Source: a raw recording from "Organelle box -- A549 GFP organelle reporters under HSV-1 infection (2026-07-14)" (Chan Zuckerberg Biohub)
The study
Live A549 human lung adenocarcinoma cells, each well with one GFP organelle marker, are left uninfected or given mCherry-tagged herpes simplex virus 1 (MOI 3) and imaged on a spinning-disk confocal every 3 h.

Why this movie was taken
It is one of 32 infected fields (wells C2, D2) for this marker, alongside 18 uninfected fields (A2, B2), in a systematic collection; it was not chosen for what it shows. Top left: GFP, labelled EDC4 (P-bodies), but the name is doubtful: the pattern matches ATG101 (autophagosome formation sites) on other plates, so lines may have been swapped. Top right: label-free phase, one plane. Bottom left: viral mCherry, reporting infected cells, one plane. Bottom right: Hoechst (DNA), one plane. Seven frames, 0 to 18 h after virus addition; 0.351 µm per pixel. GFP is a maximum projection that may not span the full cell depth; the other panels can miss out-of-plane material. Fluorescence has gamma 0.7, fixed contrast and possible saturation; bleaching, drift and focus are uncorrected. Cells may move, divide or detach between frames.

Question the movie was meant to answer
Do the GFP pattern, cell shape, nuclear DNA stain and viral signal change after HSV-1 is added, and if so when and in which cells?

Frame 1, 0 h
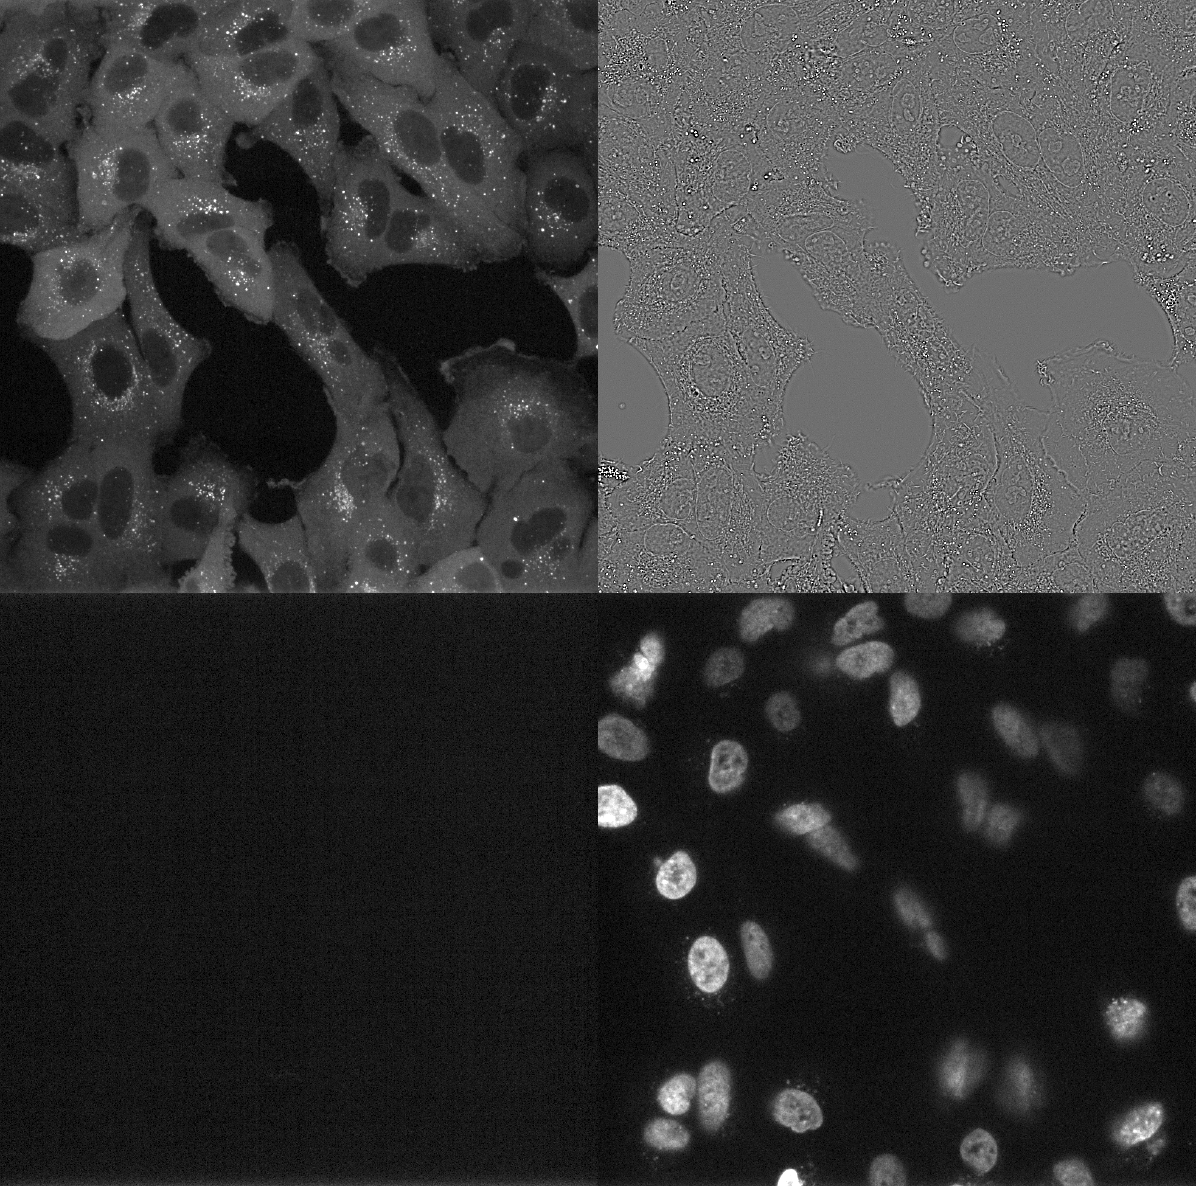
These A549 lung carcinoma cells are at the starting point of infection: virus has just been added, and no cell yet shows mCherry above background. HSV-1 normally fuses with the cell, its capsid rides microtubules to a nuclear pore, and the DNA it releases is transcribed and copied in the nucleus. Reporter signal must await viral gene expression, so its absence does not show that entry has failed.

The cells form a patchy epithelial sheet, flat and attached, with spread margins bordering cell-free gaps. Most nuclei are smooth ovals with textured chromatin and dark areas that are probably nucleoli; a few are brighter or irregular, so some variation precedes any viral effect.

The GFP protein fills the cytoplasm, is largely excluded from nuclei, and gathers in many small puncta, often clustered beside the nucleus. If it is EDC4, these are P-bodies, where mRNA is decapped and stored; if ATG101, they would be sites where the ULK1 complex starts autophagosomes. The juxtanuclear clustering perhaps favours a membrane-associated structure but cannot settle identity. HSV-1 is known to degrade mRNA through vhs and restrain autophagy through ICP34.5, so either system could respond. The experiment asks whether puncta, chromatin and cell shape change as individual cells become mCherry-positive.

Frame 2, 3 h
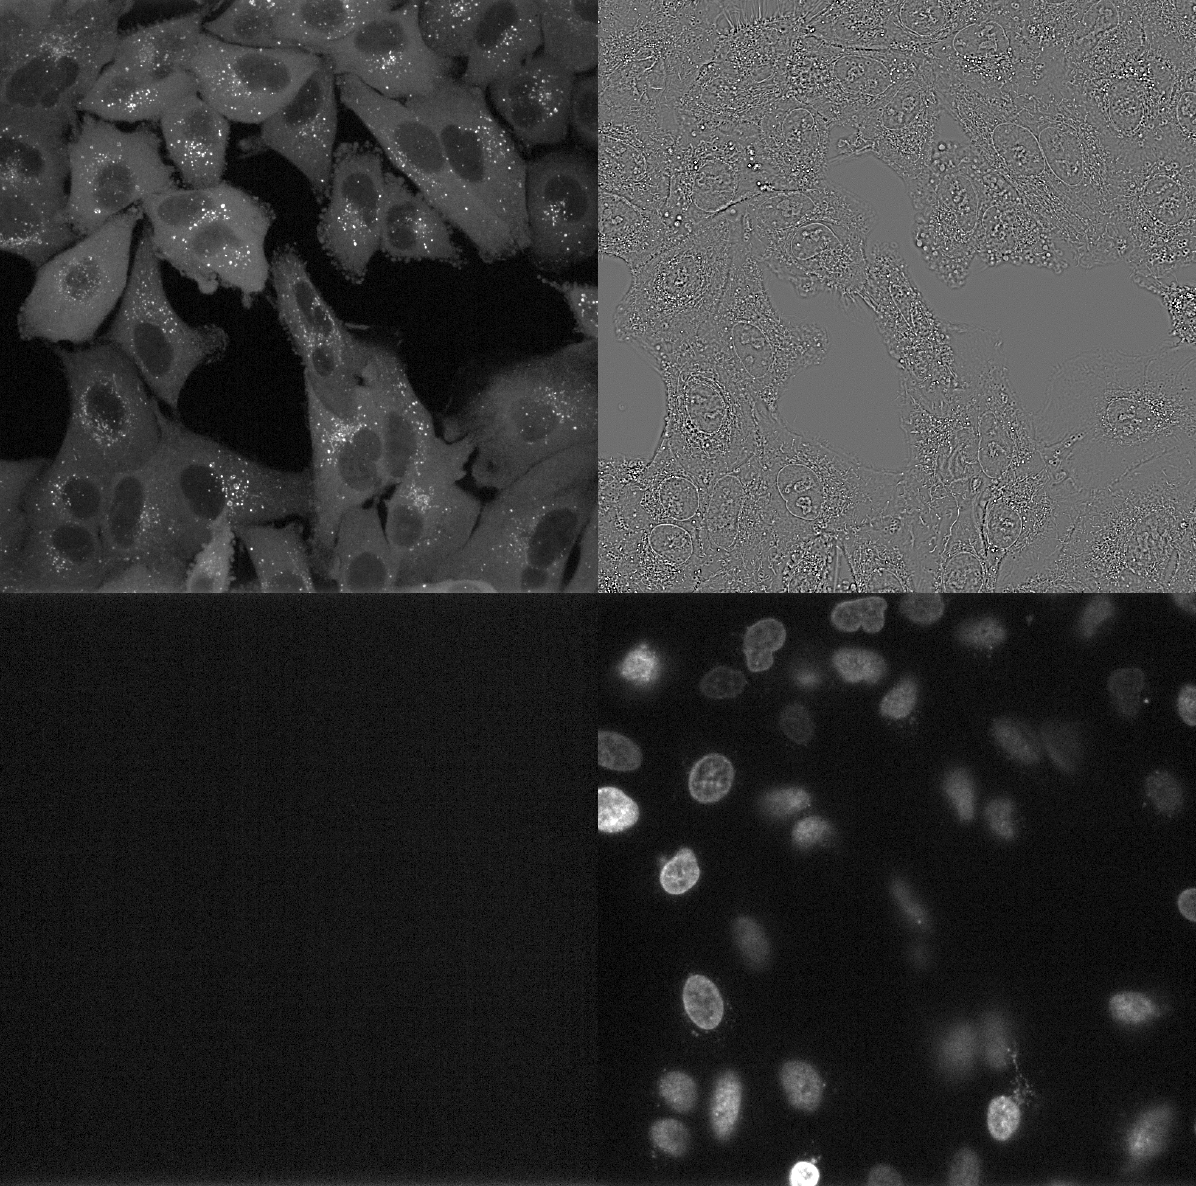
The cells are probably in the silent or early phase of infection: no cell shows mCherry above background, so infected and uninfected cells cannot yet be separated. Elsewhere, HSV-1 immediate-early and early genes are active by 3 h, but this reporter may need later expression or more time to mature.

The sheet is already remodelling. Several cells beside the gaps have drawn in their broad lamellae, leaving narrower bodies with beaded, bleb-like margins, while a lower cell has extended across part of a gap. Retraction suggests altered adhesion or actomyosin tension, but ordinary migration or handling stress could also explain it.

GFP puncta persist and look bigger or brighter in some cells, still mostly beside nuclei, so neither candidate structure has dispersed. Some nuclei now have a sharper DNA rim and clearer interior, perhaps early chromatin displacement by viral compartments; focus differences are an equally good explanation, since neighbouring nuclei have blurred.

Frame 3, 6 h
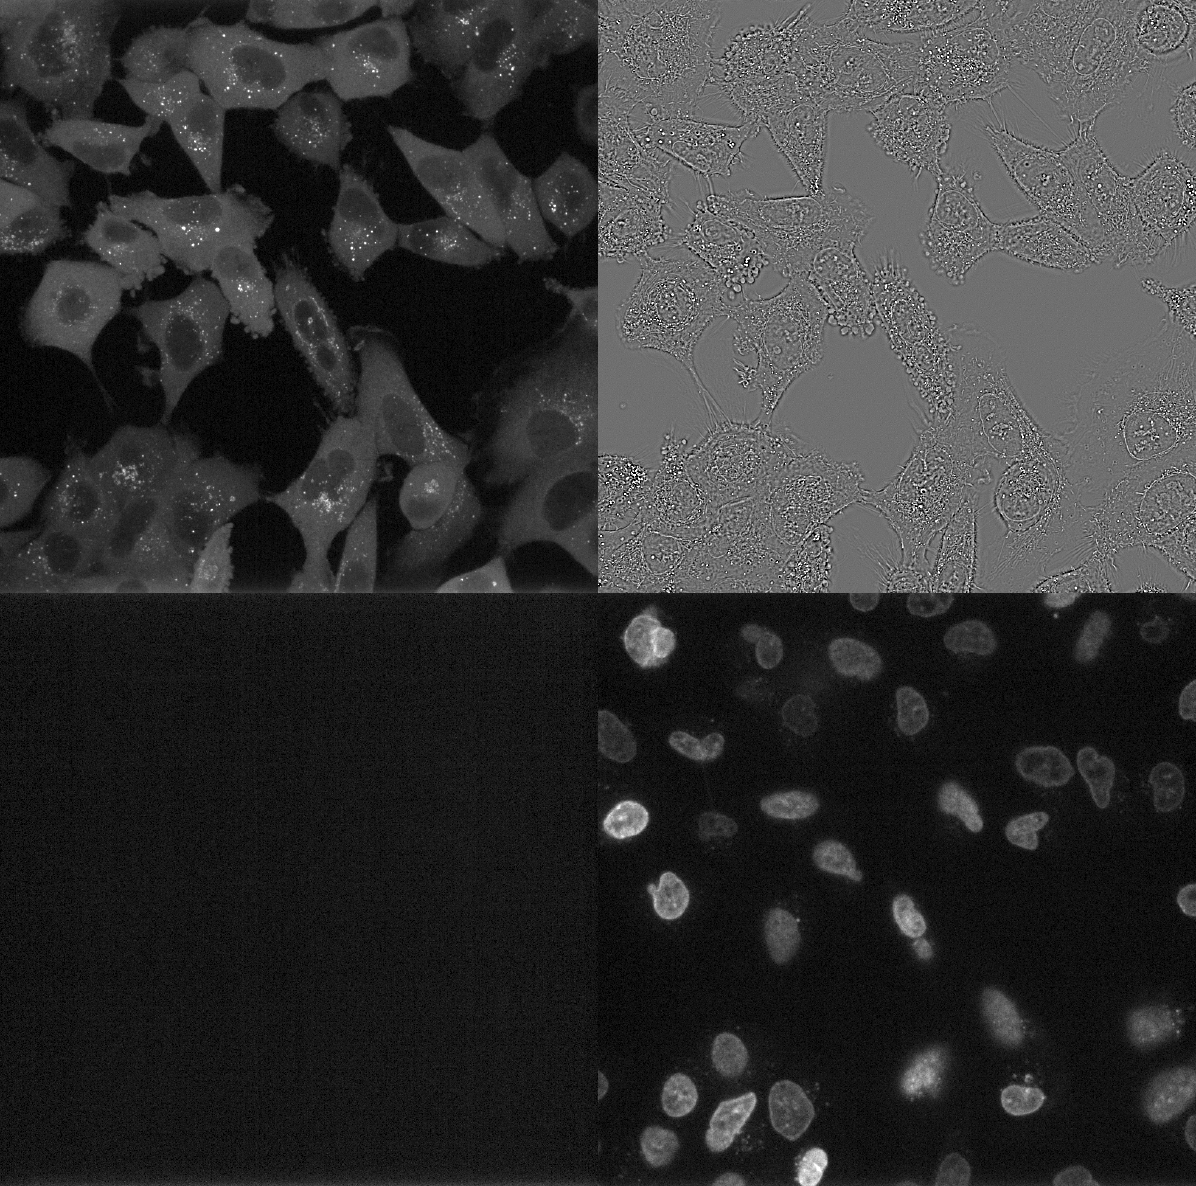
The sheet is coming apart into individual cells as adhesion, contractility or both change. Neighbours that shared long borders at 3 h now touch at narrow points or not at all, and the cell-covered area has fallen from about 76% to 57%. One cell at the left trails a thin tail, probably a retraction fibre still anchored where its body used to lie. Several margins remain blebbed or spiky, and one cell at the lower right has rounded up over a flatter neighbour. Two uninfected fields of this experiment kept spreading over the same hours, so the retraction probably follows virus exposure, although no cell yet shows clear mCherry to link it to expression.

GFP puncta persist near nuclei, but about a third fewer are countable than at 3 h. Their density per cell area is nearly unchanged, so crowding in contracted cells could account for part of this, alongside dispersal, bleaching or focus.

Several nuclei are indented or lobed, perhaps deformed by contracting cells, and many blurred at 3 h are now sharp. Both nuclei of the elongated pair at the upper right show a Hoechst rim with a patchily cleared interior, a possible first sign of chromatin displacement by replication compartments, though their blur at 3 h hides when it began.

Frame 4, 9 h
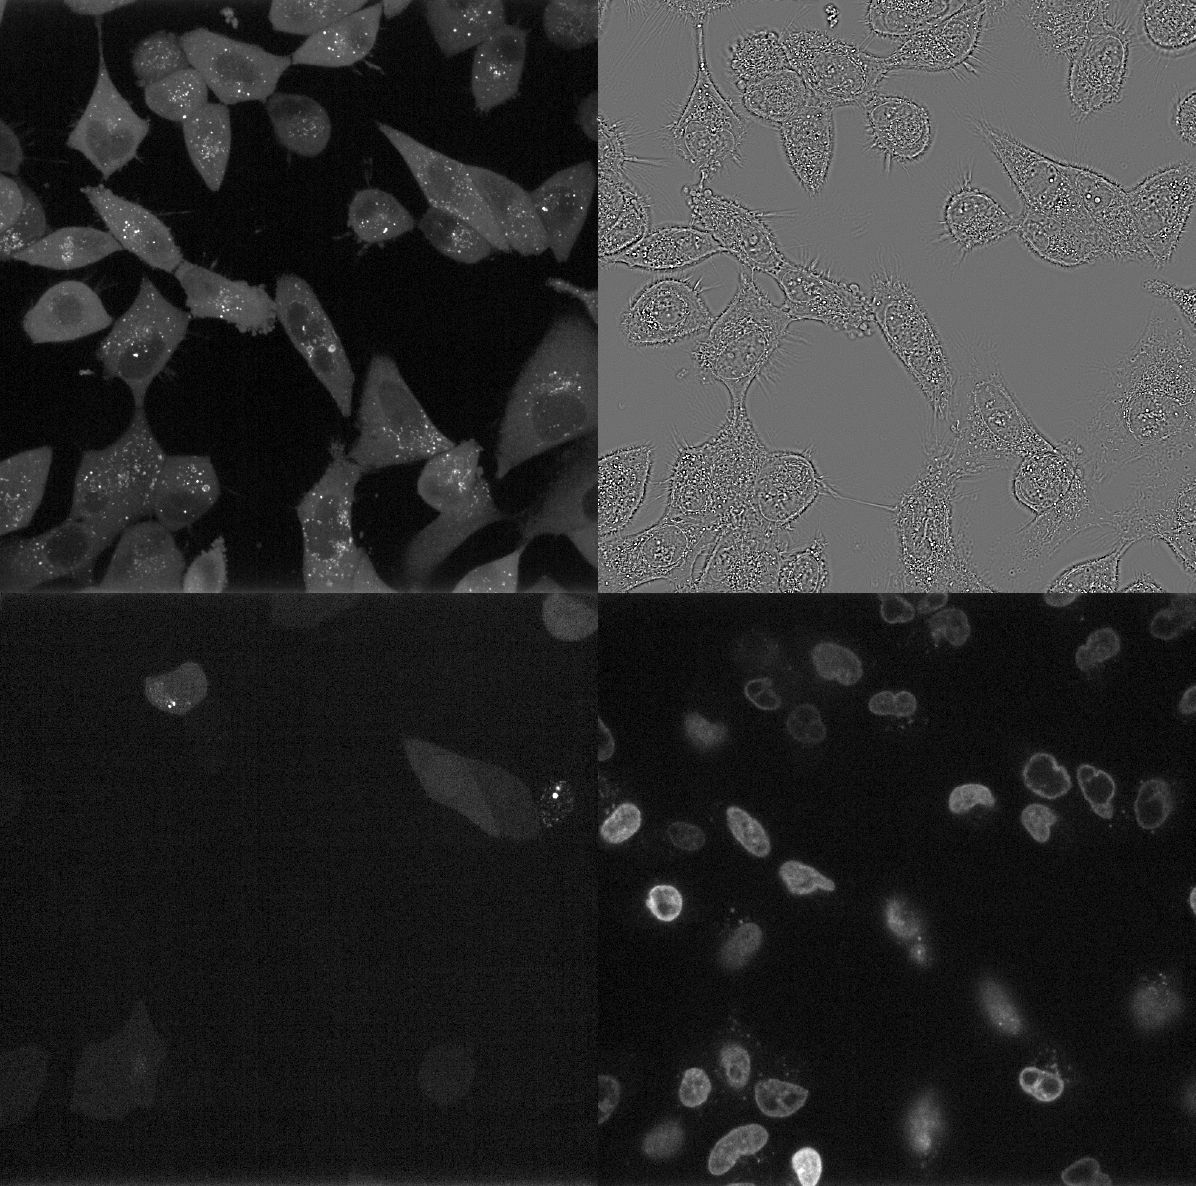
Infection has reached detectable viral gene expression in a minority of cells, in step with a nuclear change. Diffuse mCherry now fills the elongated pair at the upper right, one cell of the upper cluster, a rounded cell at the upper edge and, faintly, a few lower cells. In the pair, nuclei that were only patchily cleared at 6 h now have a sharp Hoechst rim around a dark interior, and the upper-cluster cell's nucleus is rimmed and partitioned. Expanding replication compartments push host chromatin outward in this way (PMC6832731), so displacement is now well supported, though Hoechst does not show the compartments. Bright mCherry specks in the upper-cluster cell and in the cell beside the pair overlie the nucleus, inside the Hoechst outline, so concentrated viral protein in the nucleus fits better than cytoplasmic degradative vesicles.

Retraction continues in mCherry-negative cells too, leaving rounded or spindle-shaped bodies with fibres. It may precede detectable reporter or be indirect.

GFP puncta remain in positive cells and are denser per cell area than at 6 h, but the cells have shrunk and the field's total has not recovered. In a lower positive cell they have scattered from a juxtanuclear cluster. A few ring-like structures hint at vesicles, weakly favouring ATG101.

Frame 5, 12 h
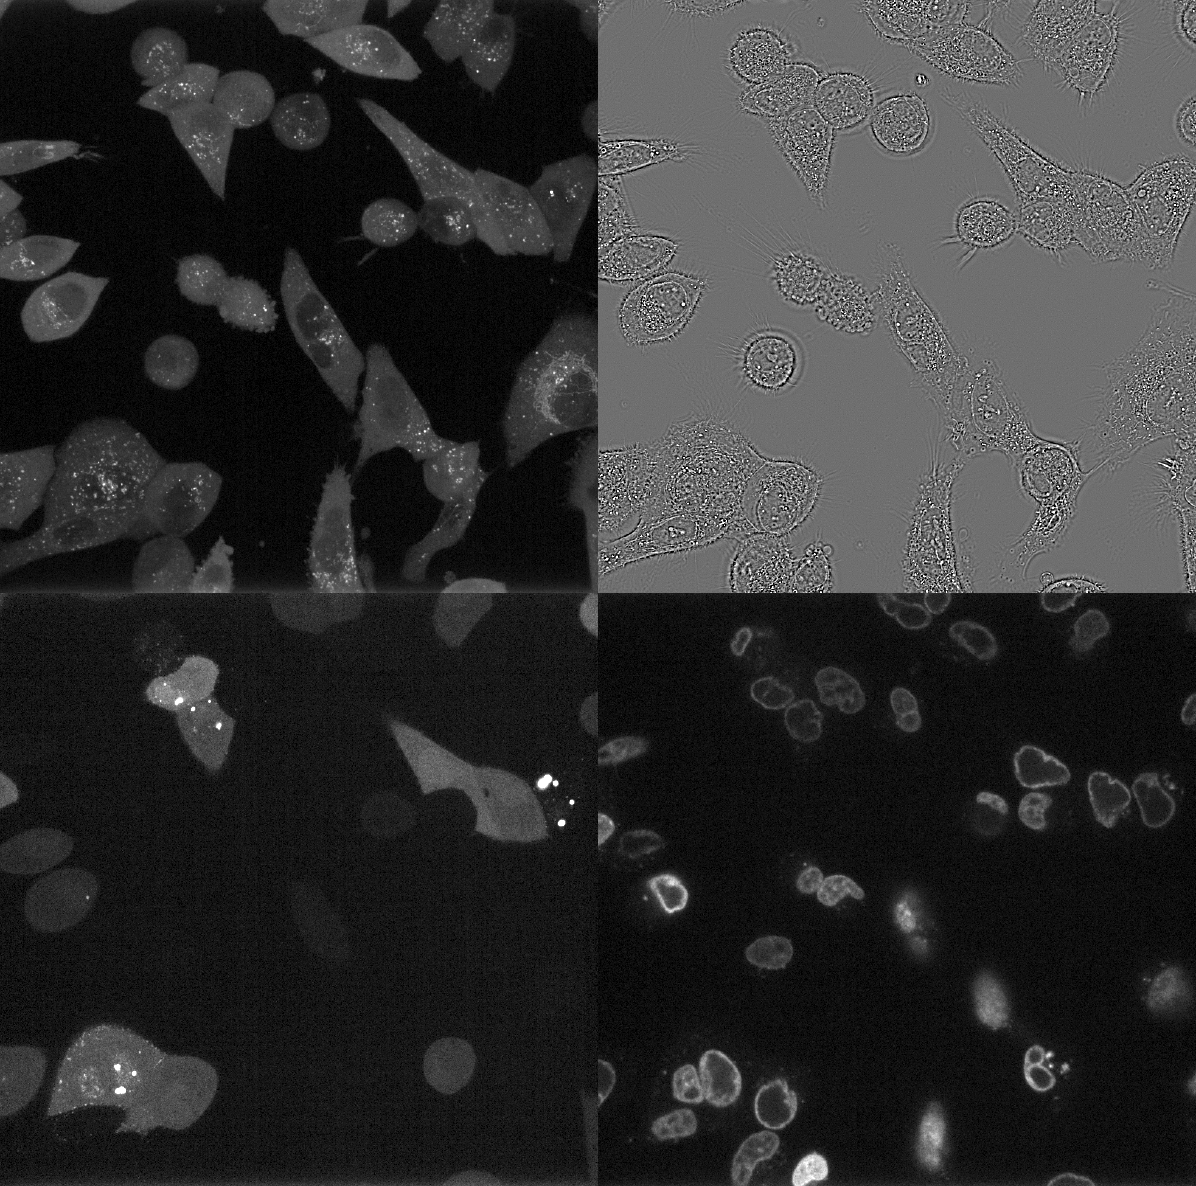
Viral gene expression is advancing at different speeds in different cells, and mCherry now marks about 40% of the cell-covered area, up from 8%. It has brightened in the elongated pair and the lower-left group, and appeared or become clear in a second upper-cluster cell, two left-hand cells, a central spindle and several rounded cells. This could reflect asynchronous first infections, spread or fusion; the movie cannot separate them.

Nuclear remodelling advances unevenly. The pair's nuclei and two in the lower-left group are hollow or clearing behind a Hoechst rim, consistent with growing replication compartments, while other lower-left nuclei keep texture. One left-hand nucleus was already rimmed at 9 h, before its cell showed mCherry, so chromatin displacement can precede detectable reporter. Most of the brightest specks lie inside nuclear outlines.

Rounding does not track reporter level. The bridged cell, now a detached sphere with few puncta, and the two contracted central cells are mCherry-negative, other spheres are faintly positive, and the brightest cells mostly stay spread.

GFP puncta persist in positive cells, and one left-hand cell gained a juxtanuclear cluster. In the large right-hand cell, which lacks clear mCherry, GFP now also traces a dense thread-like network around and across the nucleus. Threads suggest binding to an organelle or filament system, perhaps mitochondria, and are unlike ordinary P-bodies, but neither marker nor cause is established.

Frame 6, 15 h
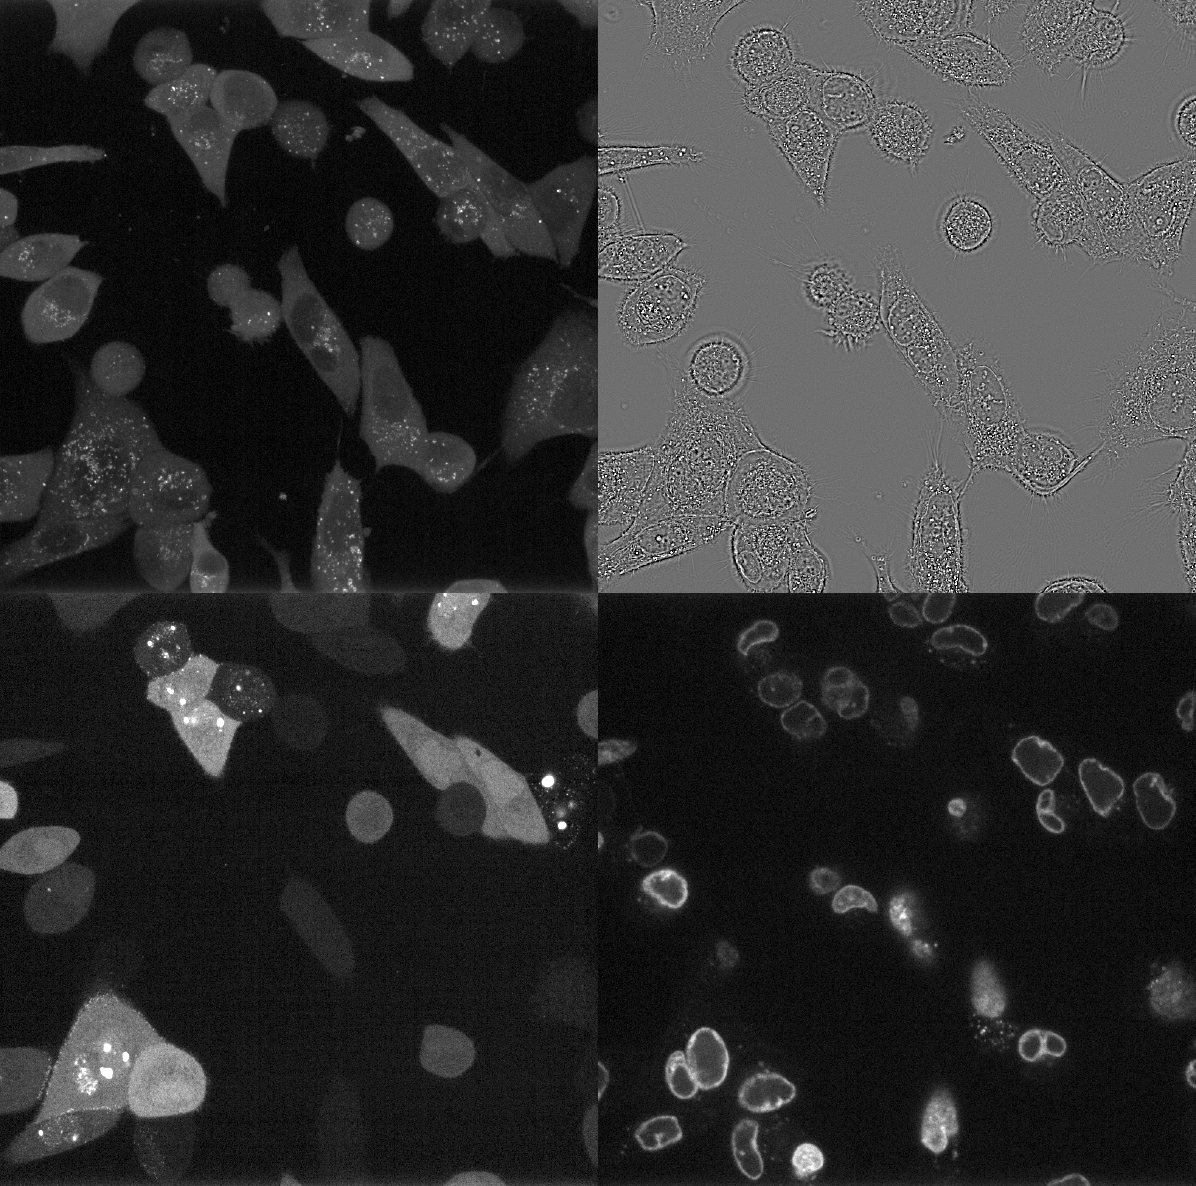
Viral gene expression is rising and reaching more cells, and chromatin displacement is following the same course. Diffuse mCherry strengthens in the upper cluster, the elongated pair and the lower-left group, where a previously dark cell is now positive. Several lower-left nuclei that kept interior texture at 12 h are now hollow, with a Hoechst rim, as expected if replication compartments keep expanding.

Two rounded upper-cluster cells show bright mCherry specks with little diffuse signal. Many of these specks lie within their nuclei, one rimmed and the other partitioned, which favours the cells' own viral expression over material taken up from neighbours. The larger lower-left nuclei also contain bright specks.

Rounding now overlaps more with infection: the brightest lower-left cell has rounded up, the free sphere left of the elongated pair is clearly positive, the round cell lying against the pair has turned positive, and the sphere that detached by 12 h shows a faint signal. The contracted central cells remain negative, so rounding can still occur without detectable reporter.

GFP puncta persist in positive cells. In the large right-hand cell, now very faintly mCherry-positive, the thread-like network of 12 h is no longer visible and only scattered puncta remain. The GFP protein's association with those threads was therefore either brief or has moved out of the imaged depth.

